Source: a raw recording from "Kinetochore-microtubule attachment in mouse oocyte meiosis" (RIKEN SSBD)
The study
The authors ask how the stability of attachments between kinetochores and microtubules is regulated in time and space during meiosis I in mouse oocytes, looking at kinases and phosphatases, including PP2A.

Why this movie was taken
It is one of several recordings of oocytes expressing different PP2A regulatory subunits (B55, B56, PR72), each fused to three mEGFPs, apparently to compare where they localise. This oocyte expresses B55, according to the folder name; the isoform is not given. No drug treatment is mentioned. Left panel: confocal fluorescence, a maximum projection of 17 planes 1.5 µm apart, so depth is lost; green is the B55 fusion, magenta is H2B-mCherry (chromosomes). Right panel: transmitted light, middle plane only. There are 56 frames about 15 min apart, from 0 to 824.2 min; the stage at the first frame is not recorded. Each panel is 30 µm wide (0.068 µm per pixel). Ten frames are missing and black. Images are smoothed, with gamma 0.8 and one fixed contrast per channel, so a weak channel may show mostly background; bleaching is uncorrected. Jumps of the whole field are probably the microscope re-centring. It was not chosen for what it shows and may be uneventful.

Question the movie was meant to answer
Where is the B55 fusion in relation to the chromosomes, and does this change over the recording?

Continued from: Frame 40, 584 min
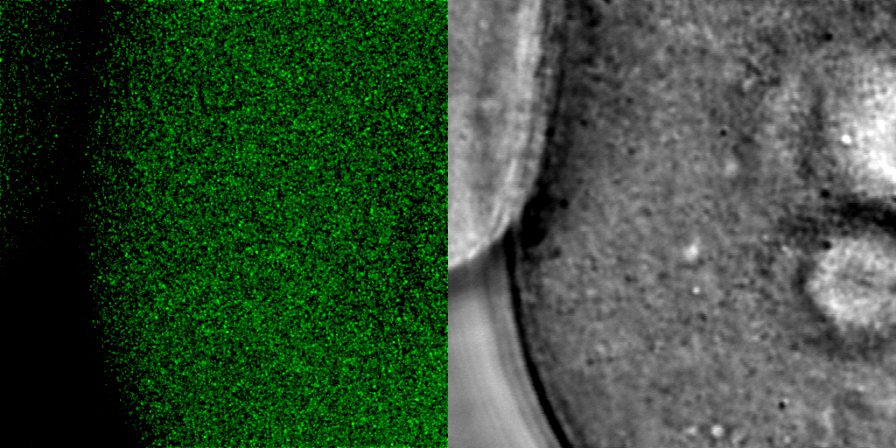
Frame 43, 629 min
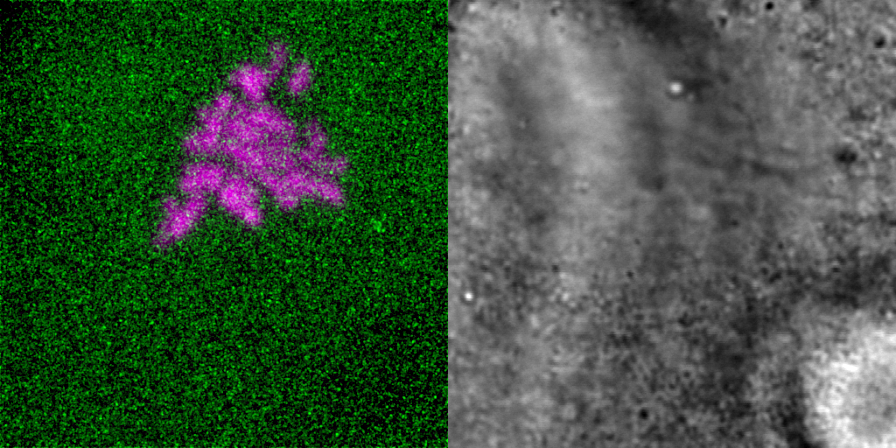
The oocyte has probably entered prometaphase II, as one condensed chromosome set comes back into view between 614 and 629 min. Mouse oocytes go straight from meiosis I into meiosis II and keep their chromosomes condensed [PMC4418673]. The chromosomes lie in a smooth, organelle-poor territory with faint streaks beside them, as expected if a re-forming spindle excludes larger organelles. They form a loose group, about 13 by 14 µm, of lobed and elongated bodies, not a thin plate.

These are most likely dyads spreading out from the tighter 8 by 11 µm set of 554 min. The group has about a fifth less chromosome area and H2B signal than the bivalents had at 539, and a sister oocyte whose anaphase I was recorded shows a similar fall between its two divisions. The H2B drop is less than half, which overlap in the bivalent group and changed depth could explain; a change of cell cannot be ruled out completely. The rounded neighbour shows no chromatin through 599 min, so the polar body remains a probable reading.

B55 is diffuse, without convincing enrichment on these chromosomes. The sharp-edged, roughly 8 µm sphere at 599-614 min may be a microinjection oil droplet rather than a vacuole.

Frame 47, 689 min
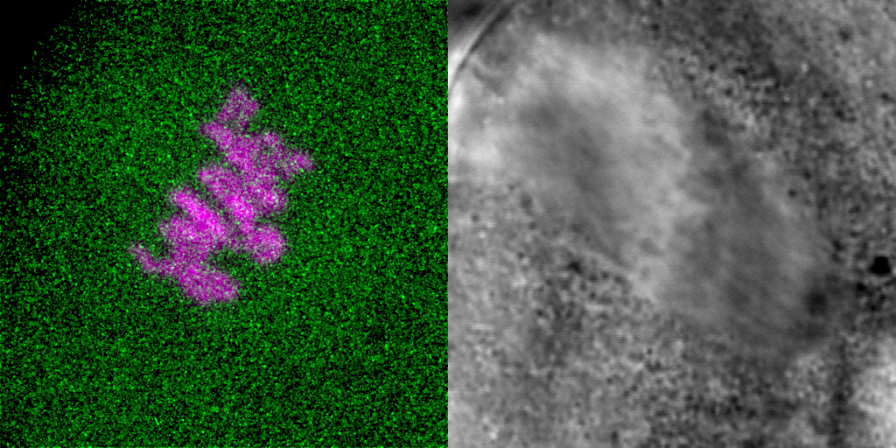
This oocyte has built a clear bipolar spindle, very probably that of meiosis II, and its chromosomes are congressing to the equator after a brief scatter. In transmitted light, the organelle-poor territory resolves into a streaked, barrel-shaped spindle about 27 µm long. At 659 min a chain of chromosomes trailed toward one pole, spreading the group about 17 µm along the axis. That reach falls to about 12 µm by 674 min, with three bodies still apart, and about 10 µm by 689, when the outliers have joined an uneven plate near mid-spindle. Microtubules are probably balancing their pull, although projection overlap could exaggerate tightening.

The scattered bodies are slimmer than the bivalents were in prometaphase I, with narrow parts near 1.1-1.2 µm against about 1.5-1.7 µm, as expected of dyads left after homologues separate. One pole faces the nearby cortex. Metaphase II spindles in mouse usually settle parallel to the cortex [PMC8448345], so this one has probably not reached its final position, unless tilt misleads.

B55 is not enriched on the chromosomes, where its signal dips slightly. It is about a quarter brighter in both spindle halves than in cytoplasm to either side. This could be weak spindle association, or a soluble protein in a space cleared of organelles.

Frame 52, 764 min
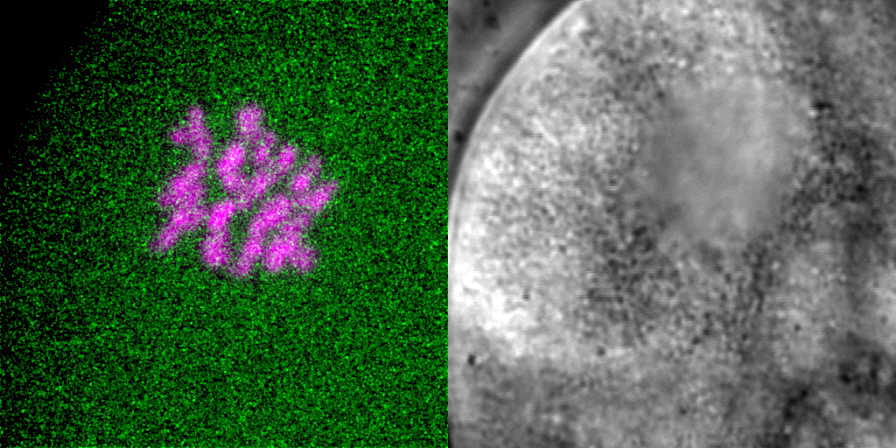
The spindle of this oocyte is probably rotating toward an end-on view, mostly between 719 and 749 min. In transmitted light, the streaked barrel, about 27 µm long at 689 min, becomes a nearly round smooth territory 11-12 µm across by 764, close to the barrel's former width. Many H2B-mCherry bodies look shorter by 749 min, and by 764 their shared direction has also swung. Actin-driven cytoplasmic movement or rotation of the whole oocyte could cause this; true spindle shortening fits less well.

Before turning, the chromosomes had not settled at the equator. Several projected poleward at 704-719 min, and one stood apart at 734-749, so the plate seen at 689 was not stable, suggesting attachments still being corrected. No segregation is visible through 734 min; afterwards, sets separated along the viewing axis would overlap in projection, so the apparent spreading to about 12 by 13 µm need not mean misalignment.

B55 remains diffuse, without visible enrichment on chromosomes in either orientation.

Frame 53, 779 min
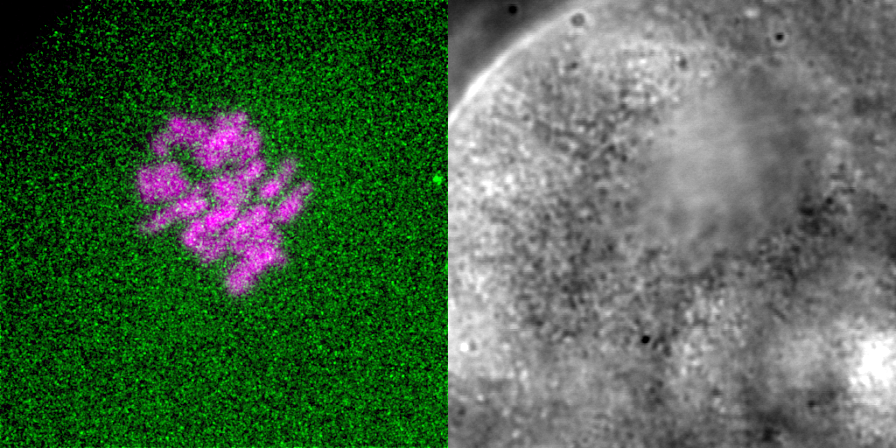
This oocyte shows no segregation by 779 min: its chromosomes still form one connected group, probably on a spindle that is tilting partly back toward the image plane. The smooth, organelle-poor territory loses its nearly round outline and widens from about 11-12 to 13 µm, with faint streaks returning inside it. Many H2B-mCherry bodies again share a direction and lie side by side. The group now measures roughly 10 µm along that direction and 12 µm across it, so it remains a loose row rather than a thin plate. Focus could soften the territory's edge, and overlap hides individual bodies.

Staying together as the view changes weakens, without excluding, the idea at 764 min that end-on viewing hid separated sets. It fits meiosis II, where mouse oocytes arrest at metaphase until fertilisation and centromeric cohesion holds sister chromatids together.

B55 remains diffuse, without visible enrichment on chromosomes. One bright speck lies about 8 µm from the nearest chromosome. Fainter specks also appeared in the cytoplasm at 674 and 704-719 min, so an aggregate or autofluorescent particle is more likely than recruitment to a spindle pole.

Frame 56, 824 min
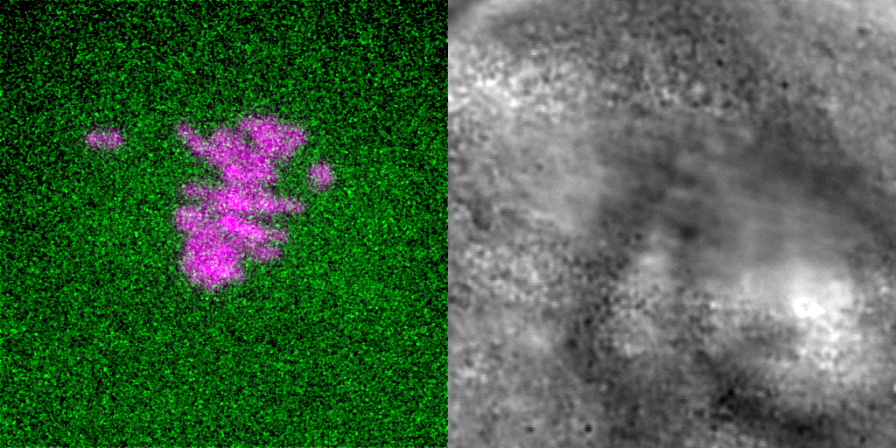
This oocyte ends the recording with a mostly aligned but imperfect plate and no bulk anaphase, as expected of an unfertilised oocyte held in metaphase II. By 794 min its chromosomes have swung so that their long bodies lie along the returning spindle streaks. By 824 the smooth, streaked territory is elongated again, so the spindle has probably turned back side-on, favouring rotation over true shortening for the change at 764 min. The main group narrows to about 9 µm along the axis and stays about 12 µm across it.

Two small bodies, each about 2-3 µm, now lie off opposite sides of the plate, roughly 9 and 5 µm from its middle. Each carries about 3% of the H2B signal, below the 5% average of 20 dyads, and the two are nearly equal. They could be sister chromatids of one dyad that separated too early, but two small, poorly attached dyads are also possible. The missing frame at about 809 min hides their departure.

B55 shows no visible enrichment on plate or outliers; it is still somewhat brighter in the spindle halves on either side of the plate. The 779 min speck does not persist. Over the recording, B55 gained access after envelope breakdown, without detectable chromosome recruitment.

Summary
The mouse oocyte starts in prophase I arrest, with its germinal vesicle keeping the B55 fusion in the cytoplasm (0-105 min). By 150 min the envelope has broken down, B55 fills the former nuclear space, and H2B-mCherry shows condensed bivalents. These spread, rearrange and take a shared direction by 285 min, probably as microtubules, unlabelled here, build a bipolar spindle. From 300 min bivalents congress unevenly: outliers join the row by 465 min, others lose alignment by 495, and the group tightens by 539 without forming a thin plate. Phosphorylation and phosphatases are known to set how firmly such attachments hold.

At 554 min two chromosome masses lie at least 23 µm apart along the spindle axis, so anaphase I has begun; the movement itself fell between frames. No chromosomes are in view at 569-614, while a probable first polar body presses against the oocyte. From 629 min a smaller set of slimmer chromosomes, most likely dyads, gathers on a meiosis II spindle that is clear by 689. The spindle probably rotates end-on and back between 719 and 824 min, ending with an imperfect plate and no bulk segregation, as expected of metaphase II arrest.

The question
The B55 fusion lies outside the germinal vesicle at 0-105 min, away from the chromatin. From 150 min it surrounds the chromosomes, with no convincing enrichment on them, whether bivalents are scattered (240 min), congressing (390 min), in anaphase (554 min) or mostly aligned in meiosis II (689 and 824 min). By contrast, the B56 fusion in a comparison oocyte forms bright spots at the chromosomes. B55 is roughly 15-30% brighter in the organelle-poor nuclear territory and later in the spindle than beside them. Two comparison oocytes with the same fusion show no such excess in meiosis I, one of them the reverse, so this is not established as spindle binding.

Nuclear exclusion is clear. The lack of chromosome recruitment is weaker evidence, because the signal is dim and grainy, projection adds cytosol over chromosomes, and kinetochores are unmarked, so a small or brief pool could be missed. Anaphase is sampled by one frame only. B55 signal around the chromosomes also falls about threefold between 150 min and the end of meiosis I, then recovers; bleaching, turnover and viewing position cannot be separated.

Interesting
First, the germinal vesicle excludes this fusion. This could keep the phosphatase from nuclear Cdk1 substrates until breakdown. Exclusion is highly certain, but its function is speculative: three mEGFPs may make the fusion too large to cross nuclear pores readily, and immunostaining has placed endogenous B55α mainly in the germinal vesicle, then throughout the oocyte after breakdown [PMC5432312]. Comparing 3mEGFP alone, a smaller tag, immunostaining and blocked nuclear export would test this.

Second, alignment is repeatedly gained and lost in both divisions (480-495, then 659 and 704-749 min). Attachments may still be undergoing correction, or excess B55 may disturb them. I am fairly confident of the early losses, less so of the later ones because the spindle rotates. Tracking kinetochores in 3D, with H2B-only controls and cold-stable microtubule assays, would help.

Third, two small bodies lie off opposite sides of the plate at 824 min, each with about 3% of the H2B signal against 5% for an average dyad. They could be sister chromatids separated too early. Confidence is low, because small dyads could look similar. Kinetochore counts in chromosome spreads would distinguish these.

